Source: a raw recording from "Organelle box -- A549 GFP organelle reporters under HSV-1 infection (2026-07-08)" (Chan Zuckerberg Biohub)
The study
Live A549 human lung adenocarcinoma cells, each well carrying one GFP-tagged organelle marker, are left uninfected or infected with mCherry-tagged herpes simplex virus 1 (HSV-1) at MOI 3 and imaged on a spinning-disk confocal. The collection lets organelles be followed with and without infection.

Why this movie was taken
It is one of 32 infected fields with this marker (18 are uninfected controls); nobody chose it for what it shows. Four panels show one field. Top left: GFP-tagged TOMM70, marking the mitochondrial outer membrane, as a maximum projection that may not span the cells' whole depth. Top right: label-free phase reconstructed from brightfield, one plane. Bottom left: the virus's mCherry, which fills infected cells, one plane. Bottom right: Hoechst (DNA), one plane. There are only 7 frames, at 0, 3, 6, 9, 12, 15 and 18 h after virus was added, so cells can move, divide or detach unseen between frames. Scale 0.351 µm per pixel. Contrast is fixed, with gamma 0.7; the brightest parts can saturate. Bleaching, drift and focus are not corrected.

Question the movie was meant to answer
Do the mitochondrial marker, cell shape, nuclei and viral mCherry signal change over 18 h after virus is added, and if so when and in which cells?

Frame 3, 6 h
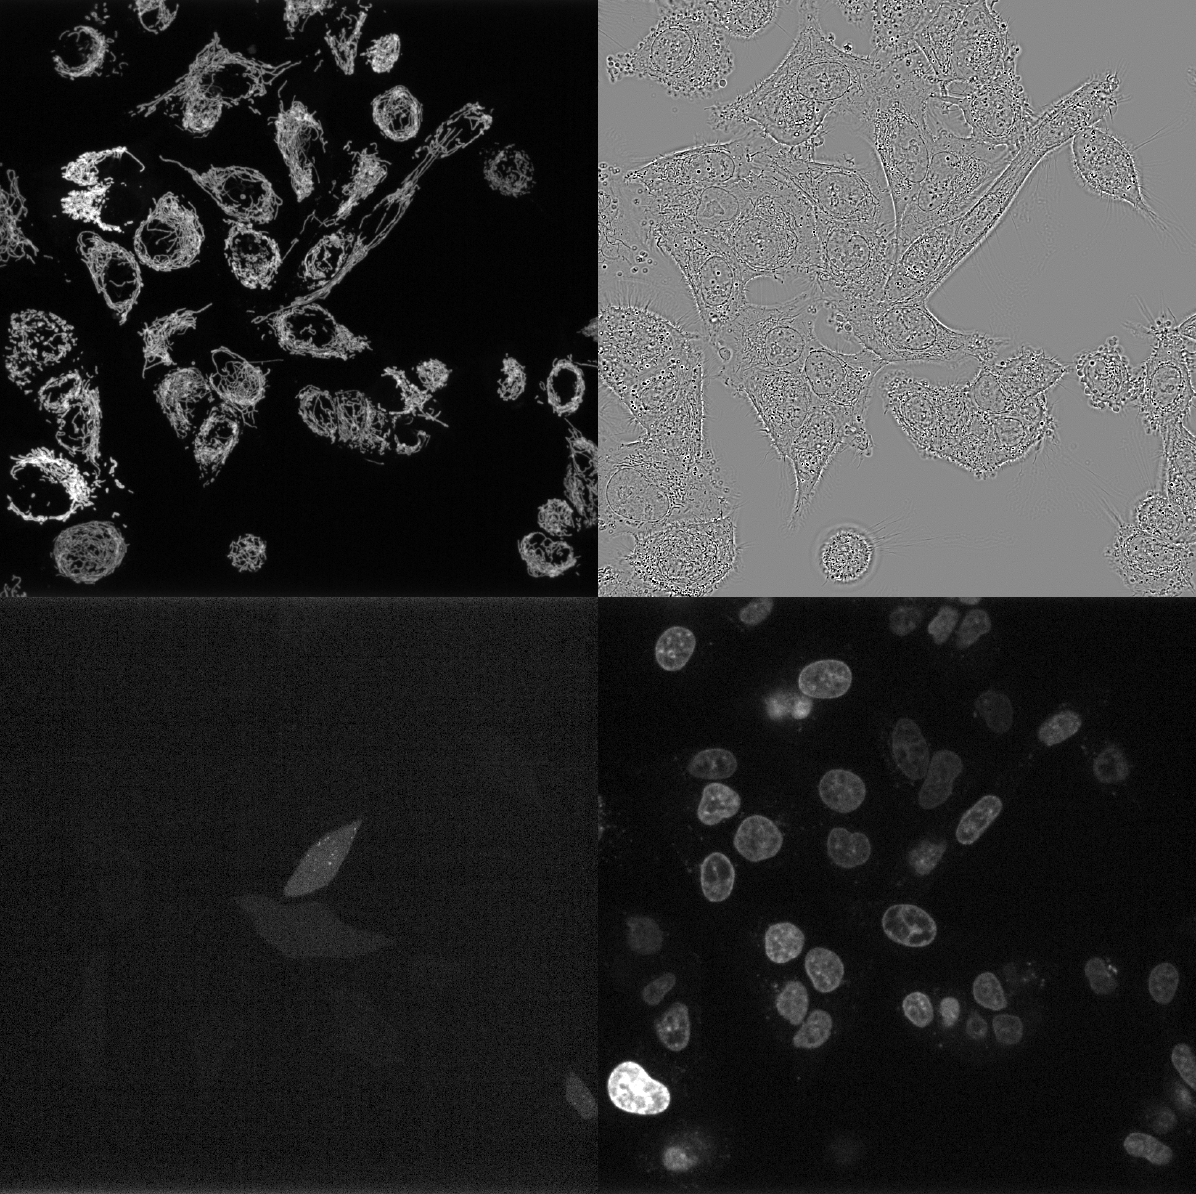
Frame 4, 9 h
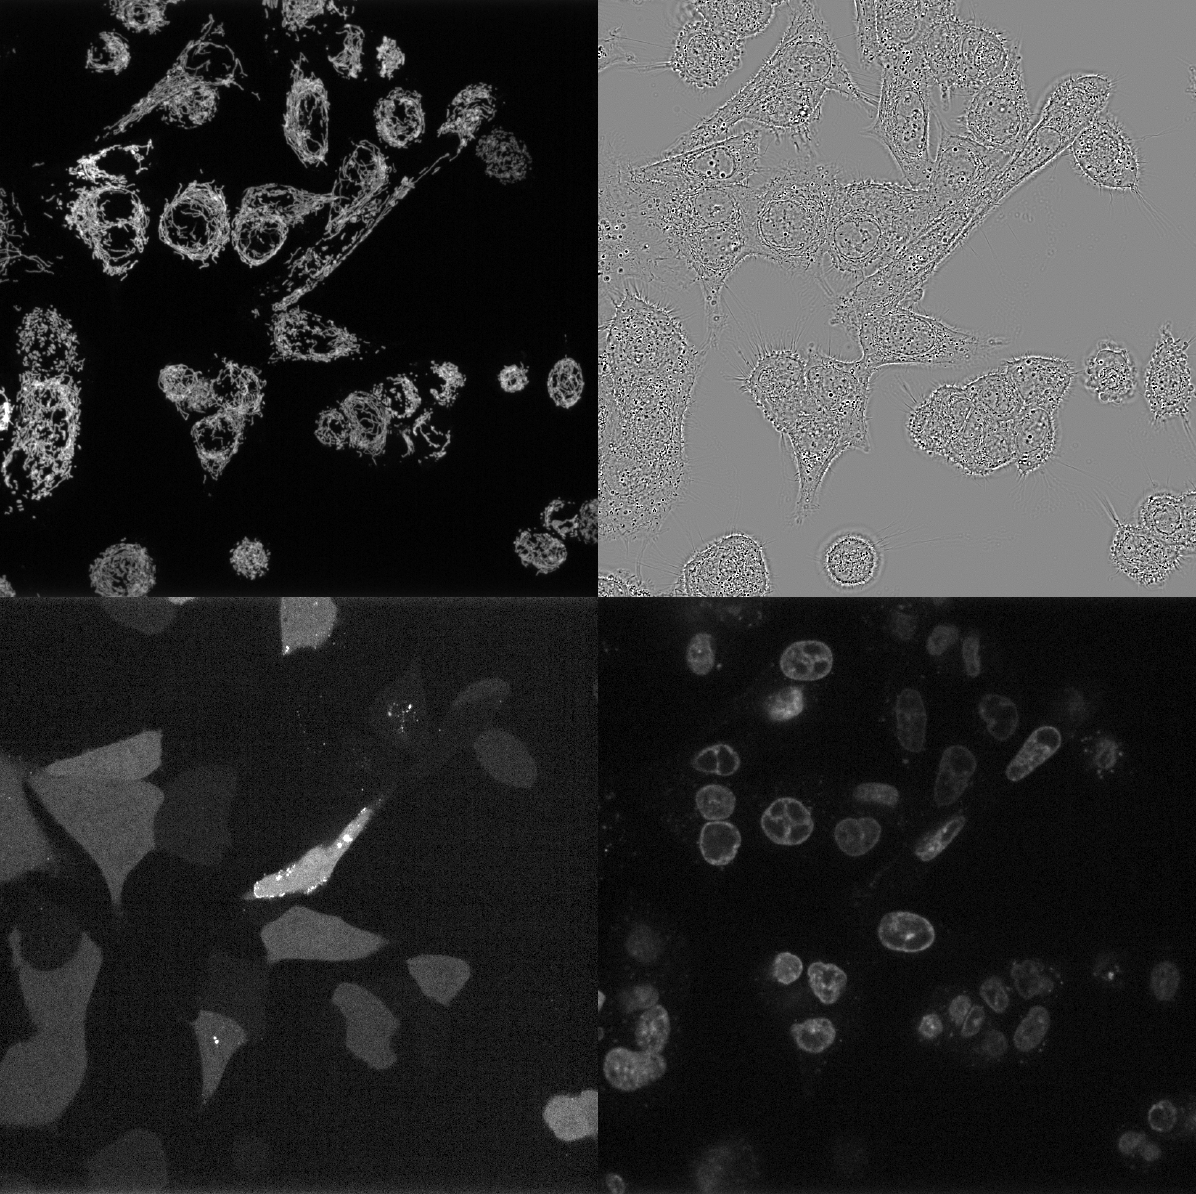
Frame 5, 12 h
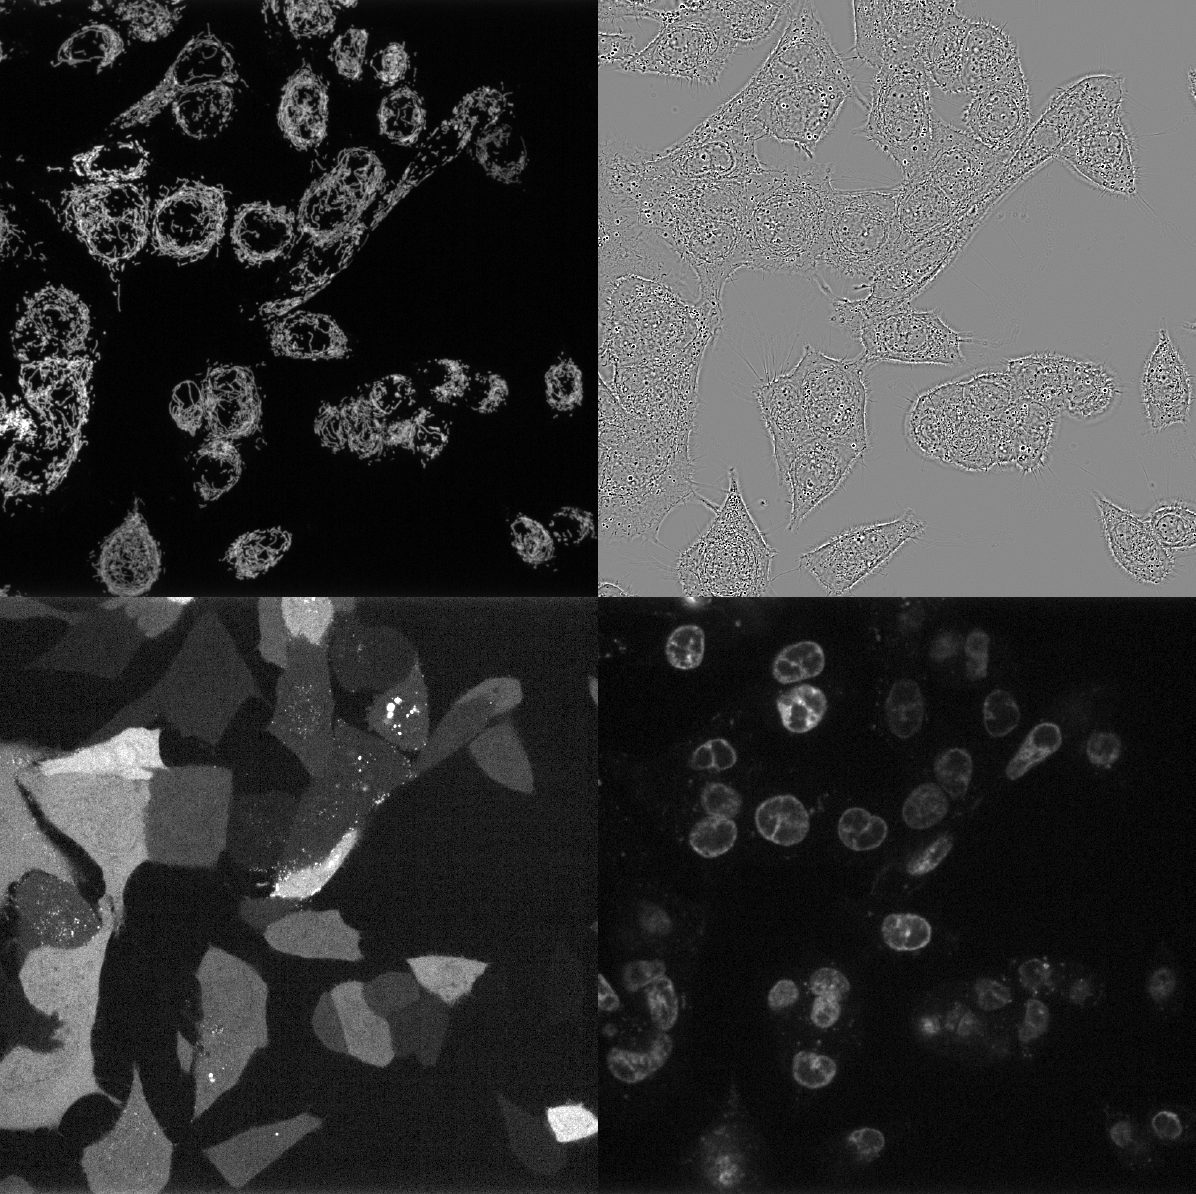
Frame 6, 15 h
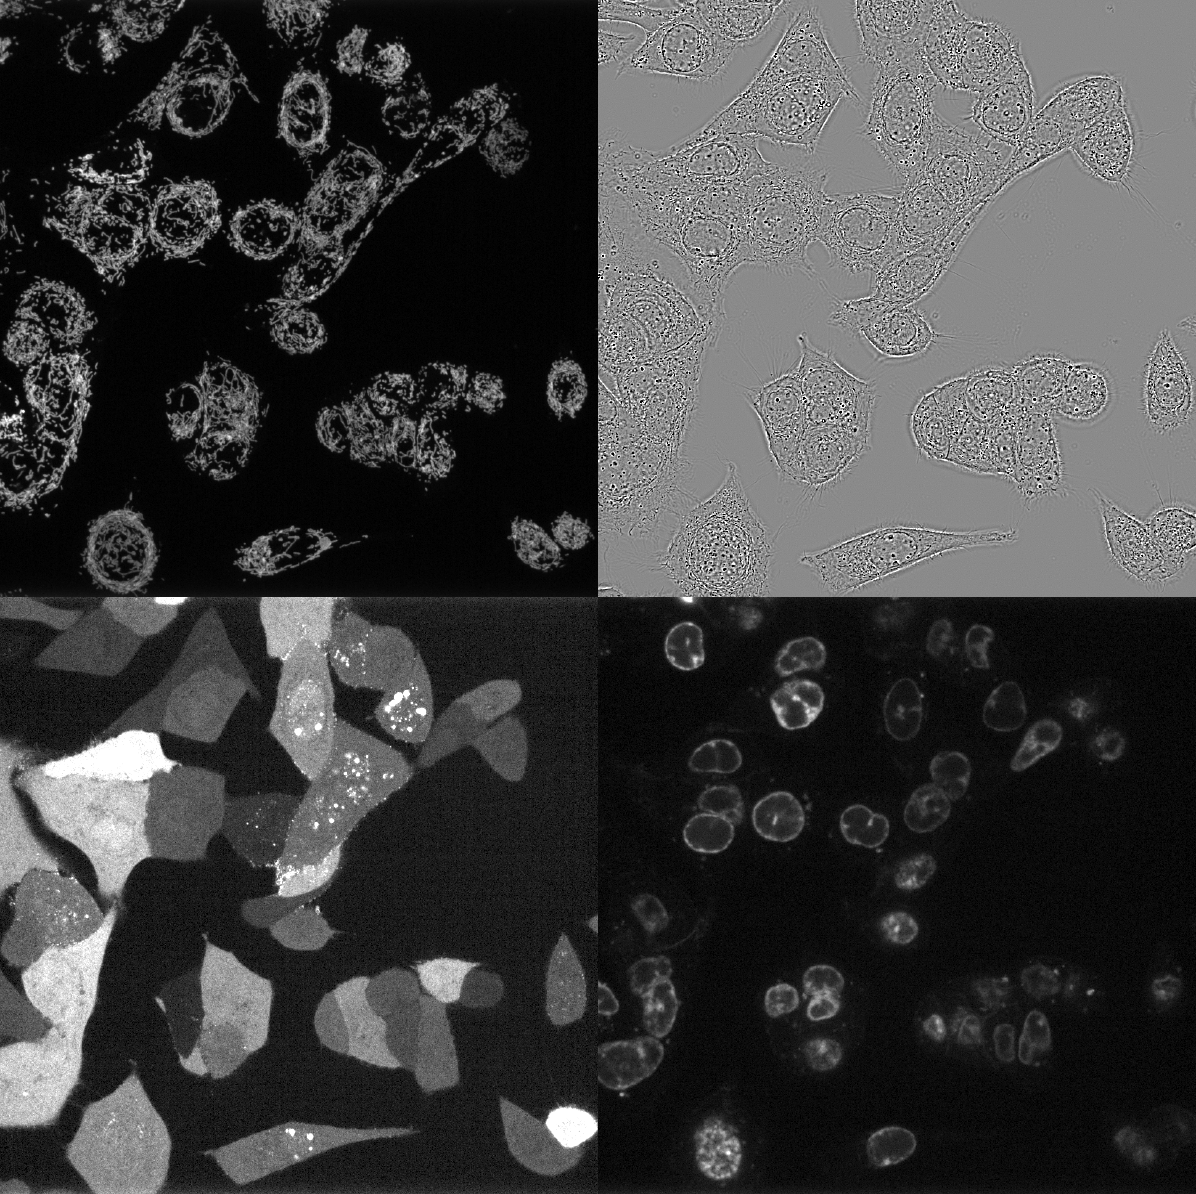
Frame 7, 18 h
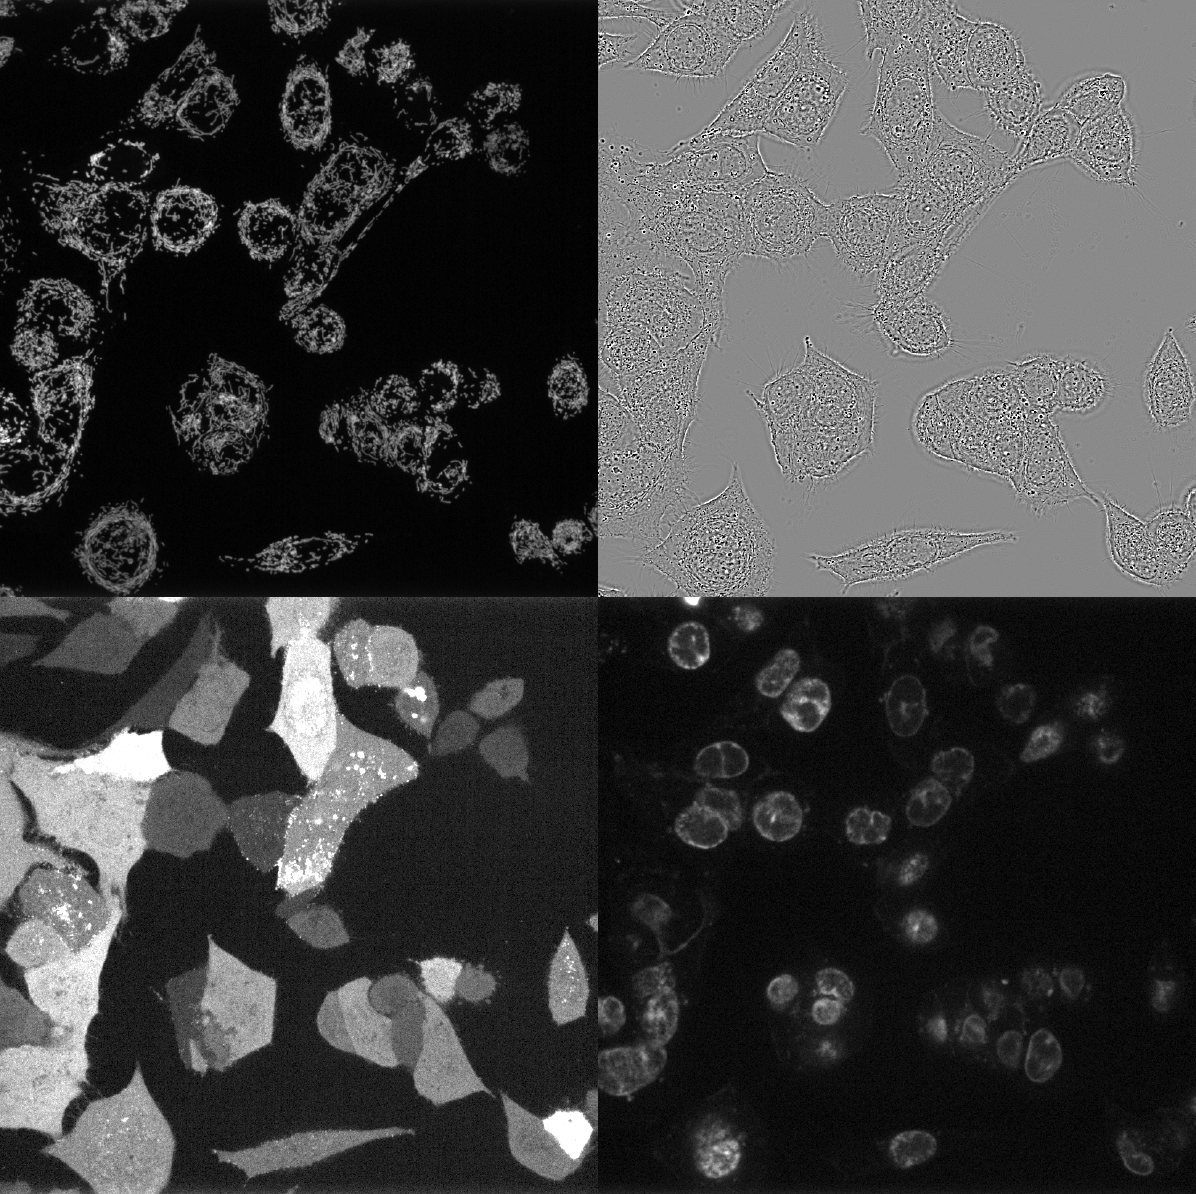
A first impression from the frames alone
Bright mCherry puncta appear in cells whose cytoplasm is still almost negative, mostly next to strongly positive cells. At 9 h an upper-central cell holds a cluster of bright puncta while its diffuse mCherry is barely above background. At 12 h its region and the rounded cell within the left-edge group are dim but rich in puncta, and by 15–18 h some puncta are large blobs. Many brighter cells, including the fused left-central pair, have few or none, so puncta do not simply scale with expression. If mCherry were made only by the cell itself, diffuse signal should generally precede concentrated puncta. Inference: these cells may have taken up mCherry-containing vesicles, fragments or virus from infected neighbours into endolysosomes, where mCherry resists acid and proteases, before or alongside their own expression. Alternatives are autophagy of the cell's own reporter, protein aggregates, or autofluorescence induced by infection. The leading cell itself has puncta from 6 h, so more than one origin is possible.

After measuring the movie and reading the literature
Red viral-reporter specks in still-dark infected cells
In herpes-infected lung cancer cells, a handful of cells showed bright red viral-reporter specks while the rest of the cell was still dark or faint, but counts across four fields could not show whether the specks came from neighbouring cells or from the cell itself.

When mCherry-tagged HSV-1 infects these A549 cells, the reporter mostly appears as an even glow. The first reader noticed bright specks in cells that barely glow, thought them commonest beside bright cells, and proposed uptake from infected neighbours.

The specks are real and specific to infection. They rise from almost none at 6 h to 64 at 9 h and 194 at 12 h in this field, recur in all four infected fields examined, and are absent from both uninfected fields at 9-18 h.

Specks in a nearly dark cell are rare. Of 14 cells with at least two specks at 9 h, 5 are dim and 7 already glow well. One is convincingly at control level (diffuse 2.1, five specks, then 102 at 12 h); another, in a second well, is at 6.1. The reader's main example is ablaze with specks but its cytoplasm is already positive (31-41), and it touches no bright cell.

The tests that uptake needs mostly failed or could not be run. Specked dim cells are not commoner beside touching bright cells (p=0.55-0.65); only a 39 µm radius gives p near 0.04, in 2 of 12 settings. Specked dim cells did not turn on faster than others (n=4 against 61, p=0.66). Among cells newly specked at 12 h, 7 of 11 already glowed 3 h earlier, and at 15 h 4 of 4 did, the order expected of self-made specks. For the rest, frames 3 h apart cannot give an order.

One place favours transfer: in B3_0, specks around a single bright cell thin out with distance across a dim neighbour whose glow rises later. The main field shows no steady gradient. Red dots beyond cells in B3_6 at 18 h are ambiguous, since they were absent at 15 h and fibres from a withdrawn cell cross part of that ground.

I therefore put transfer of material, on or in recipients, at about 45% for the early specks in dim cells, against 35% for the cell's own reporter gathered in lysosomes or aggregates. Neither is shown. mCherry is a single plane, so no projection made the specks, but overlap in depth and unseen movement could place specks in the wrong cell.

Microvesicle transfer of HSV-1 is published (PMC5923088), as are particle clusters at cell edges (PMC10002666) and persistence of red proteins in lysosomes (PMC10085801). I found no report of specks before glow in this setting, so at most this is a new case of a known kind, resting on very few cells.

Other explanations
1. The cell's own early mCherry concentrated in lysosomes by autophagy, or aggregated: 35%. For: glow precedes spots in 7 of 11 cells at 12 h and 4 of 4 at 15 h; no contact effect; red proteins related to mCherry resist lysosomal acid and proteases (PMC10085801). Against: 1 cell with 5 spots at diffuse 2.1, and the row of spots beside the B3_0 bright cell.

2. Viral assembly or egress sites, if the tag marks a virion protein: 12%. For: spots at edges, junctions and protrusions, as known for HSV-1 (PMC10002666). Against: mCherry fills cytoplasm and nucleus; the record does not give the construct.

3. Display or sampling: about 5%. mCherry is one plane, so it is not made by a projection; but thin parts of a bright cell above or below a dim one, spots out of plane, and cells moving between 3 h frames can produce 'spots in a dim cell'. Gamma 0.7 raises faint signal relative to bright and was undone. Spot loss in bright cells is partly saturation (99.9th percentile 255 at 15-18 h).

4. Autofluorescence, bleed-through or noise: about 3%. Controls show none at 9-18 h. Hoechst at spots mostly null but slightly raised in two of nine frames (z 2.5 main 15 h; 2.1 B3_0 12 h); GFP not raised.

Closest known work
Nearest: PMC5923088 (passages opened). Microvesicles from HSV-1-infected oligodendrocytic cells carry virions, attach to and enter naive cells and start infection. Same idea of transfer; differs in using isolated vesicles and dye, not neighbours followed live. Left as new here: only the sight of reporter spots in a few still-dim A549 cells, origin unproven.
PMC10002666 (passages opened): live HSV-1 egress, particles gather at periphery and contacts. Same edge pattern; tags virion proteins in producing cells.
PMC11915793 (passages opened): review of HSV-1 virions, L-particles and vesicles acting on bystander cells; no comparable imaging in the passages read.
PMC10085801 (passages opened): red fluorescent proteins persist in lysosomes.
Not opened, abstracts only: PMC5742154, PMC7550753 (L-particles), PMC12510583 (virus-induced migrasomes), PMC5142513 (nanotubes).

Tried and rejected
First spot run gave no output, redone in a check. Watershed regions counted background as cells; proportions dropped. A check crashed; redone as 25. 
Red dots outside mCherry-positive cells in B3_6 at 18 h were first taken as shed particles left behind: weakened, because they are absent in the same ground at 15 h and phase shows thin fibres from a withdrawn cell in part of the area, so arrival, fibres or a focal shift are all possible; strict mask leaves 6 dots.
Phase texture is stronger at spots in the main movie and B3_6 (z 3.1-4.7 at 12-15 h) but not in B3_0 (z 0.4-1.6), and GFP avoidance could be cell geometry; not used as proof of vesicles.
Spot counts in blob-filled or saturated cells not used: the upper-central cell scores 0 at 12-18 h although blobs are visible.

